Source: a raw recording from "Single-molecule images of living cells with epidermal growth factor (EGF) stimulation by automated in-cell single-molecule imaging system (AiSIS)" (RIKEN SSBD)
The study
The deposit holds one short movie per well from the inner 60 wells of a 96-well plate, apparently imaged in sequence on one day; 33 wells are available here. In the group's paper on this system, serum-starved CHO-K1 (Chinese hamster ovary) cells expressing human EGF receptor fused to GFP were found, focused and imaged automatically, and a robot added EGF (up to 60 nM) or mock solution.

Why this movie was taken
It is one field from a plate-wide survey of receptors in living cells, not chosen for an event. Grey is EGFR-GFP in the basal plasma membrane, seen by TIRF with 488 nm light (label and optics inferred). A spot can be one receptor, a cluster or unresolved neighbours. 100 consecutive frames, 33 ms apart, 0 to 3.3 s; 512 x 512 pixels, 0.072 µm per pixel, 37 µm across. This well's EGF dose or mock treatment and the time since addition are unknown; no addition is recorded during the movie. Intensities were scaled to 8 bits, so brightness cannot be compared between movies and the brightest spots may be clipped. Frames were lightly smoothed and shown at one fixed contrast, without time binning or photobleaching correction.

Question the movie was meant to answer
How are EGFR-GFP spots distributed in the basal membrane, and how do their positions and brightness behave over about 3 s?

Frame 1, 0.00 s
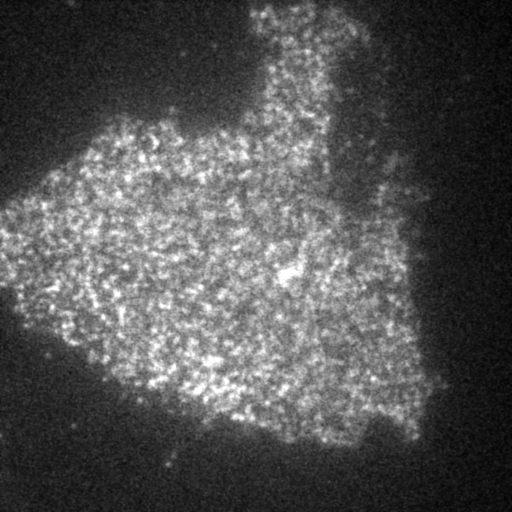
This is the underside of a CHO-K1 cell pressed against glass, its plasma membrane carrying human EGFR fused to GFP. CHO-K1 cells are known to have little or no EGFR of their own, so signalling here would depend mainly on the introduced receptor. In other work, unliganded EGFR diffuses as a mixture of monomers and preformed dimers. EGF stabilises active dimers, whose kinases phosphorylate each other's tails and recruit adaptors such as Grb2; receptors then cluster, slow down and enter clathrin-coated pits. The movie tests this mobility and clustering over 3 s, long enough for lateral movement but short for following a whole internalisation.

At this moment the receptor occupies nearly the whole adherent footprint, a broad body with a narrow arm, so densely that most spots merge and few can be read as single molecules. Spots stand out more strongly along parts of the margin and in the arm, while the interior is more diffuse, perhaps from closer contact or less out-of-focus signal at thin edges. Beside the arm, sparse signal suggests membrane lifted off the glass or a thin, receptor-poor sheet. One patch almost 2 µm long is probably a membrane fold, a near-surface endosome or a receptor cluster. A still frame cannot reveal whether EGF has bound.

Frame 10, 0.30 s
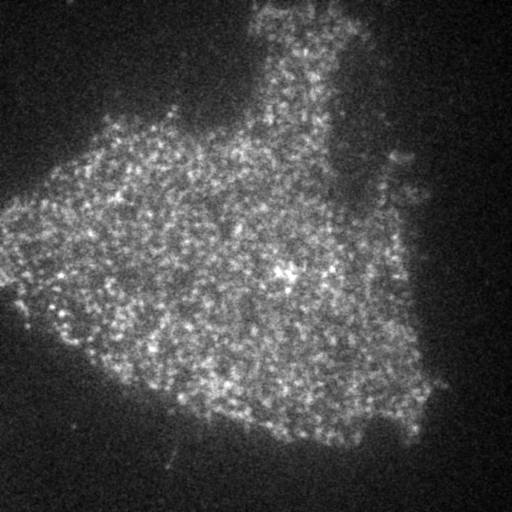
Receptors are rearranging laterally within a membrane whose outline barely moves. In 0.3 s most of the fine EGFR-GFP pattern has been replaced, its correlation with the starting pattern falling to about a quarter in the interior, while the arm, the notch and the margins hold their places, so the turnover is not whole-cell motion. Membrane EGFR-eGFP in CHO cells diffused at about 0.1 µm²/s [PMC6650801], which would carry a receptor roughly 0.35 µm in this time, enough to reshuffle so crowded a field. GFP blinking and camera noise must add to the change. A few spots do not join in: one near the lower-left margin and one between the central patch and the right margin stay within about 0.15 µm, so part of the receptor population is probably held.

The receptor signal also falls by about 16% across the whole footprint, most likely because GFP bleaches as illumination begins; endocytosis would not remove receptors this fast or this evenly. The central patch stays put and resolves into several spots as it dims, partly because it was clipped at first; a receptor-rich cluster or fold fits better than one compact endosome. A smaller bright group that emerges near the upper-left margin persists over several frames, perhaps receptors briefly confined together or chance overlap.

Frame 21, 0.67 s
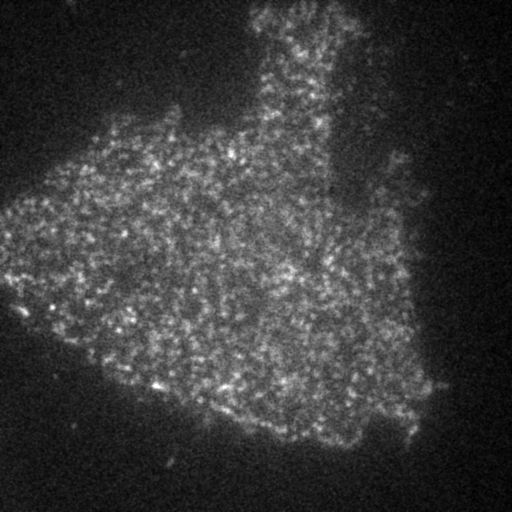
EGFR keeps mixing laterally, but its main local concentration holds. The central patch dims and its spots rearrange, yet it stays about 1.5 times as bright as the membrane around it, much as at the start, so its loss is mostly the bleaching shared by the whole cell. Diffusion at typical EGFR rates should blur a 1-2 µm enrichment within about a second or two, so receptors may be passing through a favoured region, or membrane relief may keep the site bright. By contrast, the upper-left group breaks into separate spots and is lost by about 0.6 s, as expected of brief confinement or chance overlap.

Near the lower-left margin one spot stays in place throughout at nearly constant brightness, suggesting receptors held by a coated pit, the cortex or an edge fold. At the tip of the slender projection beside the notch, EGFR-GFP brightens until about 0.5 s, against the bleaching, then falls back by 0.67 s; receptors gathered there briefly or the tip moved closer to the glass. The lower margin now stands out as a bright rim, probably because curved membrane there packs more receptors into each pixel while the interior dims. The footprint itself barely changes.

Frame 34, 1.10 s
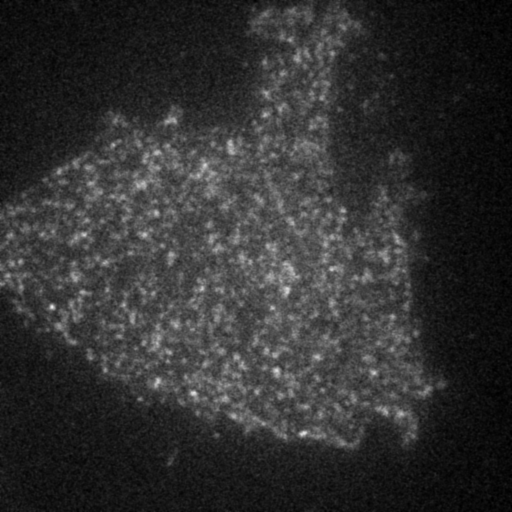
EGFR-GFP keeps exchanging places across most of the basal membrane, but a few sites hold their signal. The central enrichment is still about 1.5 times as bright as its surroundings at 1.10 s, with its internal spots rearranging from moment to moment, so it outlasts the roughly one second in which free diffusion should begin to blur it. Receptors may be passing through a partly confining region, or a fold or closely apposed membrane may keep the site bright; a near-surface endosome is not excluded.

At the lower-left margin, the stationary spot persists within about 0.1 µm, and it has barely lost brightness since the start while the cell has lost over 40%. A spot that steady probably holds only one or a few fluorescent receptors, because a large cluster would have bleached with the rest. Another bright site farther along the edge also remains, consistent with tethered receptors, coated pits or curved membrane. A bright neighbour at the far-left edge is gone almost at once, so not every edge spot is stable. Elsewhere, bright interior spots mostly last only a frame or few. The footprint holds, while overall dimming continues, probably through bleaching.

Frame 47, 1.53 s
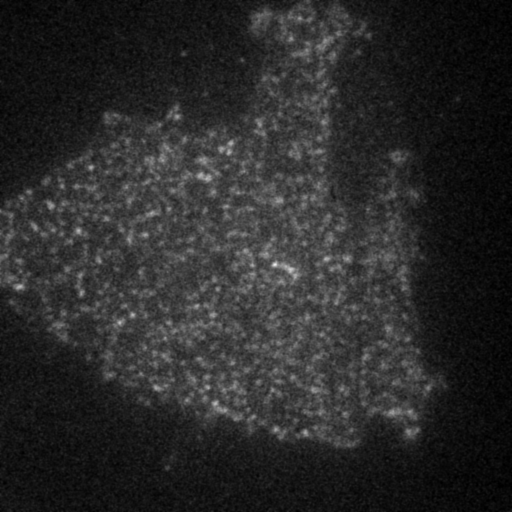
EGFR-GFP at the central site has drawn into a narrow arc about 2 µm long. Its scattered spots line up by about 1.40 s and are still aligned at 1.53 s, while the surrounding pattern keeps turning over. Receptors on a membrane fold or a tubular endosome near the surface would look like this, but so would a chance alignment of spots within a favoured patch, and the arc is too new to choose. A second, smaller enrichment in the upper interior, about 1.4 times its surroundings, also keeps its place throughout the interval, although its spots rearrange, as if receptors were passing through a favoured region or shallow membrane relief.

The stationary spot at the lower-left margin, by contrast, disappears between about 1.43 and 1.50 s, after holding its position and brightness since the start. A receptor let go would at typical EGFR rates need several frames to move clear, and internalisation should take longer still, so bleaching or blinking of one or a few GFPs is the simplest explanation. The other bright site on the lower margin has weakened but is still faintly visible. The footprint holds while its signal declines, so illumination probably still dominates the overall loss.

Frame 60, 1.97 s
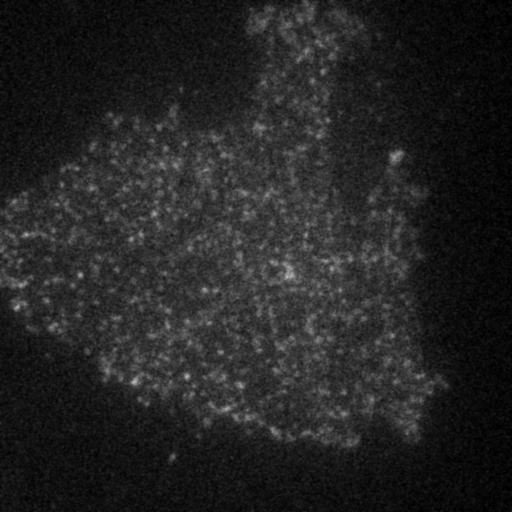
EGFR-GFP at the central site loses its arc almost at once: by about 1.60 s the line has broken into a tighter group of spots, which keep rearranging within the same small region through 1.97 s. The arc was too brief to mark a lasting tubule or sharp fold. The site itself strengthens, from about 1.5 to 1.65 times its surroundings, so receptors are still favoured there, by partial confinement or shallow membrane relief. The smaller upper-interior enrichment fades toward its surroundings by 1.97 s.

A different site, about 4.5 µm farther along the lower margin than the persistent edge spot, flares at about 1.67-1.73 s, then falls back by 1.90 s, suggesting transient receptor crowding or edge movement rather than steady growth of a coated pit. At the tip of the slender projection beside the notch, receptor signal climbs by about a third and peaks near 1.9 s, its second rise in this movie. Bleaching cannot raise it, so receptors probably gathered there or the tip moved closer to the glass. A row of receptor spots also begins to stand out between the central patch and the right margin. The overall footprint holds while the cell dims.

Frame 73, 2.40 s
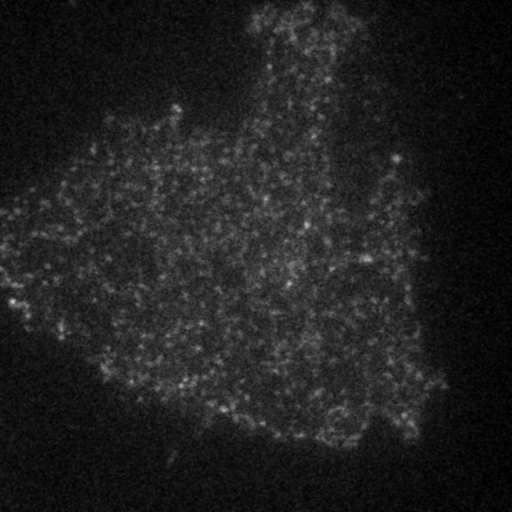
EGFR-GFP at the central site spreads from a compact hook of spots, bright until about 2.03 s, into a diffuse haze by 2.20-2.33 s, its contrast falling from about 1.65 to 1.4 times its surroundings; a couple of spots stand out there again at 2.40 s. The region outlasts any arrangement of spots inside it, which supports a leaky, favoured patch or shallow relief over one stable cluster.

Receptors also line up along a narrow track from near this patch toward the margin below the slender projection. The track keeps its place throughout and now carries about 1.7 times the signal beside it; one spot on it flares from about 2.07 s and stays bright from 2.27 to 2.40 s. The spot at its inner end has held the same position since the movie began, with little loss of brightness. Such persistence makes chance alignment less likely and suggests receptors tethered along a membrane ridge or cortical actin. A fainter oblique line on the patch's other side is clearest near 2.20 s but lost by 2.40 s.

Receptor signal rises at a small protrusion on the upper margin and at the lower-left edge, against continuing bleaching, probably through local crowding or edge movement toward the glass. The projection tip becomes more compact and has lost part of its signal.

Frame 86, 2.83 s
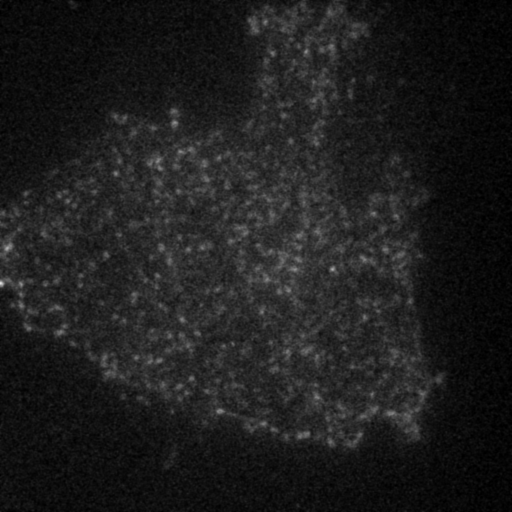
EGFR-GFP loses its concentration at the tip of the slender projection: the bright spot there weakens by 2.47 s and has faded into diffuse signal by about 2.67 s. Loss this local and quick is more than gradual bleaching of a dense field. A few receptors may have dispersed, or the tip may have lifted from the glass; bleaching or blinking of a small cluster also remains possible.

At the inner end of the narrow track, one receptor spot holds its position and brightness through to 2.83 s, while the flare farther along subsides by about 2.6 s. A spot fixed to within about 0.15 µm since the movie began, and not dimming with the cell, is best read as one or a few receptors anchored on cortical actin, a coated pit or another fixed structure, although the track itself is now less continuous. The central enrichment persists as loose, reshuffling spots at about 1.3 times its surroundings. A second patch nearer the lower margin has grown to about 1.4, so favoured regions change over seconds.

Receptors trace the lower-left edge and parts of the lower margin as thin lines by 2.83 s, probably outlining curved membrane, while bright spots there come and go. The broad footprint holds.

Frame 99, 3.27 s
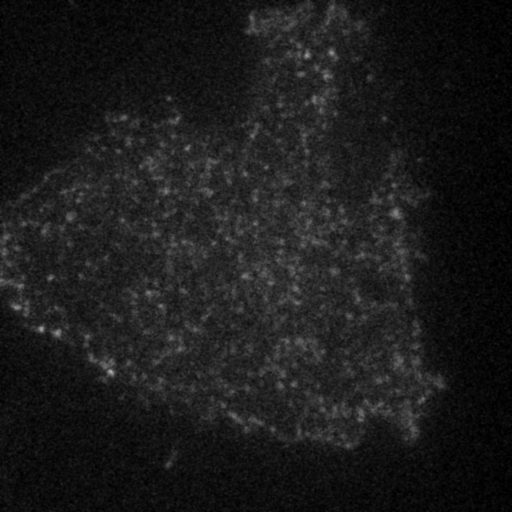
EGFR-GFP loses most of its contrast at the central site: receptor spots stay crowded there until about 3.07 s, then thin out, leaving a weak haze by 3.27 s, only about 1.1 times its surroundings and the lowest of the movie. Bleaching shared with the neighbouring membrane cannot explain a loss of contrast, so receptors have spread out or the membrane there has changed. A patch nearer the lower margin, at about 1.4, and one in the upper interior now stand out more.

The spot at the track's inner end switches off within about two frames after 2.83 s, having held its brightness until then, and a weaker spot returns within about 0.15 µm from about 3.1 s. A receptor drifting free would take longer to clear the site, so GFP bleaching or blinking on an anchored receptor, or a new receptor caught at the same anchor, fits best.

Receptors persist at two sites along the lower-left edge, shifting slightly and shining prominently at the end, consistent with curved membrane or transient trapping. A rod just outside the body, visible since the start, brightens in place, probably a retraction fibre or filopodium.

Over 3.3 s, most receptors mix quickly, a minority stay fixed for a second or more, and a few regions and edges hold signal longer. Whether EGF was bound remains undetermined.

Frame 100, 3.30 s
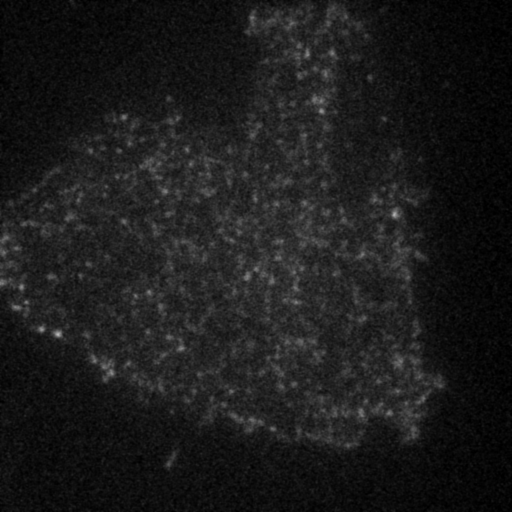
EGFR-GFP shows no resolvable reorganisation in this last 33 ms. At typical EGFR diffusion rates a receptor would move only about 0.1-0.2 µm, less than the width of one blurred spot, and neighbouring frames appear to share part of their recorded light, so a step this short cannot be separated from GFP blinking, noise and changing overlap.

Receptor spots at the right margin and the paired spots on the lower-left edge keep their places, as does the rod outside the body; the neighbouring edge group stays put but its brightest point weakens. A few small spots resolve around the central site, but its overall signal stays only about 1.1 times its surroundings, so the enrichment has not recovered. Whether this is another low or a lasting dispersal cannot be told.

The movie thus ends with a mobile receptor population, a minority of fixed spots and a few locally enriched patches that wax and wane; whether the fixed sites are traps, coated pits or membrane relief remains unresolved.

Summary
EGFR is a mobile membrane receptor that, in other work, is activated by EGF as dimers, then clusters, slows and enters coated pits. Here EGFR-GFP fills the CHO-K1 cell's basal membrane so densely at 0.00 s that most spots overlap. By 0.30 s most of the fine pattern has been replaced while the footprint holds, consistent with rapid lateral diffusion plus GFP blinking and noise. Signal falls to under 30% by the end, probably mainly by bleaching.

A minority of receptors do not move. One spot near the lower-left margin stays put for 1.4 s, and one at the inner end of a narrow track for 2.8 s; both keep their brightness and then vanish within about two frames, as expected if one or a few anchored GFPs bleach or blink. Enriched patches last longer than the spots inside them. The central one stays about 1.5 times its surroundings for 2 s, forms a brief arc at 1.40-1.53 s, then weakens to 1.1 by 3.27 s, while another grows nearer the lower margin. The track stands out from about 1.9 to 2.8 s. The slender projection's tip brightens twice, near 0.5 and 1.9 s. Endocytosis, dimerisation and EGF binding cannot be identified.

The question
Partly answered. Receptors are spread across nearly the whole footprint, densely and unevenly, with local enrichment in the interior and along margins (0.00, 0.67 and 3.30 s). Most interior spots last only a frame or few, but roughly twenty sites hold a spot for 1.6 s or more, longer than expected of free diffusion at about 0.1 µm²/s. Such mixed mobility fits EGFR in other cells, which switches between free, confined and immobile states lasting about half a second to a second [PMC4648588]. Overall brightness drops strongly, but individual sites flare or fade. Crowding prevents reliable tracking of mobile receptors, so diffusion coefficients, cluster sizes and the immobile fraction cannot be read from these frames. Without dose or timing, no effect of EGF can be inferred.

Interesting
1. The cell's rim keeps about 43% of its signal to the end, the interior only about 27%. Unbleached receptors may diffuse in from the dorsal membrane, which TIRF light barely reaches; curved membrane or uneven illumination could also contribute. The contrast is clear, the cause speculative. Test: compare edge and interior bleaching in live and fixed cells, with a uniform membrane dye.

2. Some receptors stay fixed while neighbours mix, and patches of 1-2 µm come and go over seconds. Anchors such as coated pits or cortical actin could hold the spots, and leaky traps or membrane relief the patches. The persistence is clear, mechanism is not. Test: image sparsely labelled EGFR with clathrin and a membrane dye, and repeat after mild actin disruption.

3. The projection tip gains and loses receptor signal twice, rising to about 0.5 s and again to about 1.9 s, against bleaching. Receptors may gather briefly, or the tip may touch down and lift. The changes are clear, but only at one tip. Test: ratio EGFR to a membrane marker, with interference reflection microscopy to follow contact with the glass.

